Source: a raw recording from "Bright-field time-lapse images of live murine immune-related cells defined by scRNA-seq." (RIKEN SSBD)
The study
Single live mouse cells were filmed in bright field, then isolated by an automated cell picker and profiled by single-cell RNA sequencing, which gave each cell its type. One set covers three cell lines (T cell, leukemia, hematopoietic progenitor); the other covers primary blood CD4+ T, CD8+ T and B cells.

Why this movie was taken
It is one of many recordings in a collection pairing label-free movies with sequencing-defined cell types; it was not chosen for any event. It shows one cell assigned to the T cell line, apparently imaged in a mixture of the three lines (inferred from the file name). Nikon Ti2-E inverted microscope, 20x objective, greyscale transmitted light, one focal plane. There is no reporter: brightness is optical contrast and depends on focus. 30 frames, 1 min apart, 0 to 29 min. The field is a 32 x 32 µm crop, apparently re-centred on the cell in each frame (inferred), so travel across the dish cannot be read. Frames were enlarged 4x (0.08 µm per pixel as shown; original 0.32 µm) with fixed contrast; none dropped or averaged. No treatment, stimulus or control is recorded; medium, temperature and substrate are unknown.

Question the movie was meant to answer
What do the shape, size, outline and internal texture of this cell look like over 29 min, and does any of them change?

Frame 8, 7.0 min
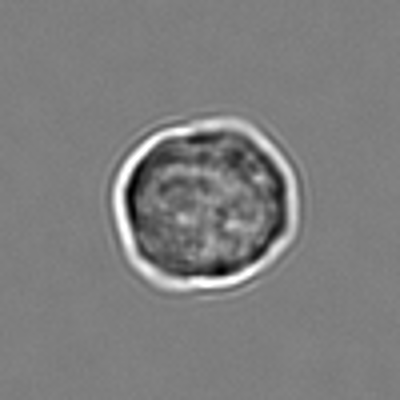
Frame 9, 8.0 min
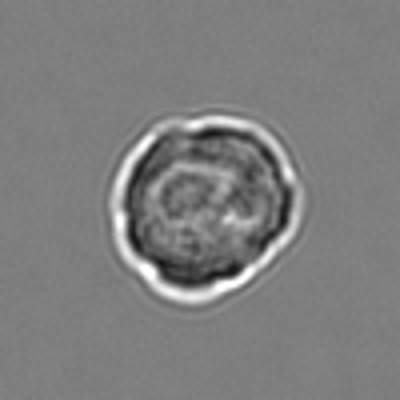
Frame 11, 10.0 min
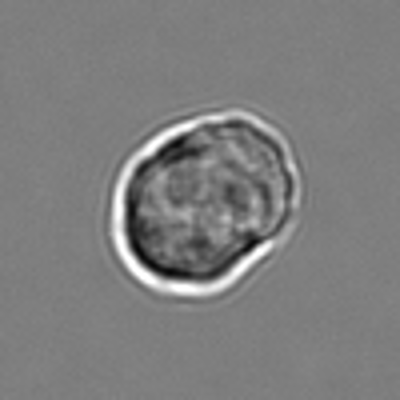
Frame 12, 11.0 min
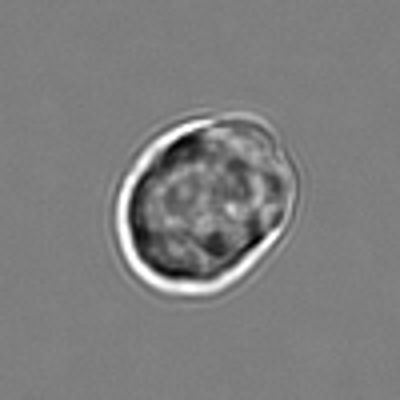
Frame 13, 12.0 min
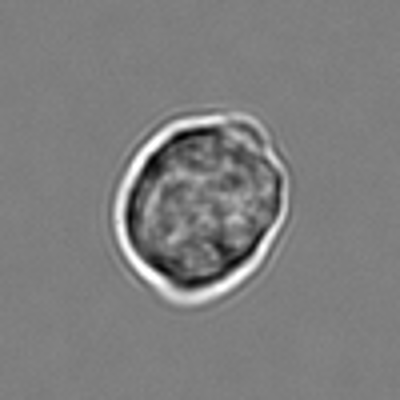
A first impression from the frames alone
Bulging may circulate around the cell in one sense, twice. Seen: the most conspicuous bulge is at the flank/base corner at 6 min, the base at 8, the former cap side at 9, the cap at 10-11, a small lobe nearer the top at 12 and the apex at 13. A similar order follows: the corner lobe at 17, the lower former cap side at 18-19, the surface above it bowing at 23, a blunt top at 24 and a dome at 26. The notes treat these mostly as shifting weak patches. Known from other rounded or blebbing cells: blebs or cortical contraction can travel around the perimeter (circus movements, cortical waves). Inference: a slow travelling zone of weak cortex would make the sequence directional instead of random. Against it: other sites bulge at the same time (6-8, 14-16 min), the choice of 'main' bulge is subjective, and 1 min sampling could alias a faster or opposite wave.

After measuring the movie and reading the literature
No proof that a T cell's bulges circle
A rounded mouse T-line cell makes shallow bulges at several places at once; measurements did not show a bulge travelling around it, though frames a minute apart are too coarse to exclude a fast or small one.

The tests this claim most needs, fast frames and a cortex label, cannot be run on this movie. What can be tested does not show bulges making two laps.

The bulges themselves are real: the right-hand cap at 10-11 min, the small lobe at 12 and the dome at 26 are plain. I traced the outline in all 30 frames and asked whether they form a moving sequence. In 29 of 30 frames there are three or more convex peaks, so an observer must choose one. Letting the computer take the point farthest out removes the choice: of 29 steps, 10 go counter-clockwise, 13 clockwise and 6 stay. The net turn is backwards over the first proposed lap and forwards, in large jumps, over the second.

Local bulges, carried by the finer shape modes, show no direction over the movie (p=0.55) or in either lap (p=0.45, 0.75). A 0.75 µm bump moving persistently at 12 degrees per minute would have been found there in 90% of trials. One present only at 6-13 min would be found in 47%. At the proposed 24-29 degrees per minute the finer modes are blind and the full test finds such a bump in a quarter of trials. Fast or brief waves are therefore unsupported, not excluded.

Some evidence favours the reader. The oval part of the shape drifts counter-clockwise at 8-10 degrees per minute, nominal p=0.004-0.046 according to null, and chains drawn on radius favour that sense in both laps. But the more favourable null is lenient (9% false positives), and the clearest episode, 8-14 min, has p=0.09 once its selection is corrected.

I considered that the whole cell turned. A few pairs near 9-12 min agree between outline and interior, but over all pairs they do not (p=0.09, 0.69, 0.81). Cell rotation is possible and unproven; the mechanism is untested.

Cropping removes travel but cannot rotate an outline about its own centroid; no frames were averaged. One focal plane could make a bulge moving in depth seem to jump.

None of five other movies shows directional local bulges, and one of three other T-line cells has a weak elongation drift. The nearest opened paper, PMC3305346, describes much faster curvature waves in non-adherent Dictyostelium. Mouse blastomeres carry cortical waves of 80-150 s, too fast for this sampling. The record contains no outline analysis. The most economical reading is several coexisting bulges, chosen into a sequence.

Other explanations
1. Cell rotation as the cause of the oval's turning (part of the 0.25 above): not established. For: a few pairs near 9-12 min agree (2 min lags +16/+18, +24/+38, +16/+14; 3 min lag +30/+32), single-step r=0.54 in 19 selected pairs. Against: with all pairs r=0.25 (p=0.093), -0.09 (p=0.69), -0.18 (p=0.81) at 1, 2, 3 min lags; steps after 12 min turn oppositely; no net interior rotation. Tumbling out of plane cannot be tested.
2. Slow travelling cortical zone: about 0.12. For: CCW drift and chains, cap then small lobe towards the top at 10-13 min. Against: no m>=3 direction; a persistent 0.75 µm bump at 9-12 deg/min would be found in 90-100%. A brief one (6-13 min only) could be missed.
3. Fast, small or aliased wave: about 0.13. Nothing positive for it; 1 min sampling and low power cannot exclude it.
4. Segmentation, focus or cropping artefact behind the drift: about 0.05. The weak halo at 11 min broke two tracings, fixed; two tracings agree in sign. Frames were not averaged or dropped. Re-centring removes travel but cannot rotate an outline about its own centroid. A single plane can make a bulge moving in depth seem to jump.

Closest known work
Nearest opened: PMC3305346 (passages). Boundary-curvature kymographs of non-adherent Dictyostelium show curvature waves at about 35 µm/min, front to back along alternating sides, absent without myosin II. Same: outline kymograph, non-adherent cells. Differs: polarised amoeba, 4 s frames, far faster than the drift here (about 1.2 µm/min).
PMC8982894 (passages): periodic contraction waves travel around mouse blastomeres, period 80-150 s. Differs: embryo cells, not resolvable at 1 min.
PMC7028084 (passages): Arp3 knock-down makes primary cytotoxic T cells bleb; no circulation in the passages read.
PMC9337749 (word search) and PMC4632591 (word search): nothing on circus movements found.
PMC5532237 (abstract only): geometry predicts bleb sites.
Circus movements are known from memory; no open paper on them was found. Left as new: nothing established.

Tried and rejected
Tracings of checks (failed at 11 and 15 min). Plain time shuffles, which test continuity as well as direction. The symmetrised-spectrum null, whose positive control was at most 3 of 20: its negatives, including protrusion rate (p=0.19), are uninformative. The AR null is too lenient (9% false positives), so its p values are nominal. Cell rotation as the leading cause, dropped after a check. The plate6_14 peak at -18 deg/min (p=0.02), which gave p=0.39 with the AR null. Filming every 2-5 s, cortex labels and depth could not be tested here.

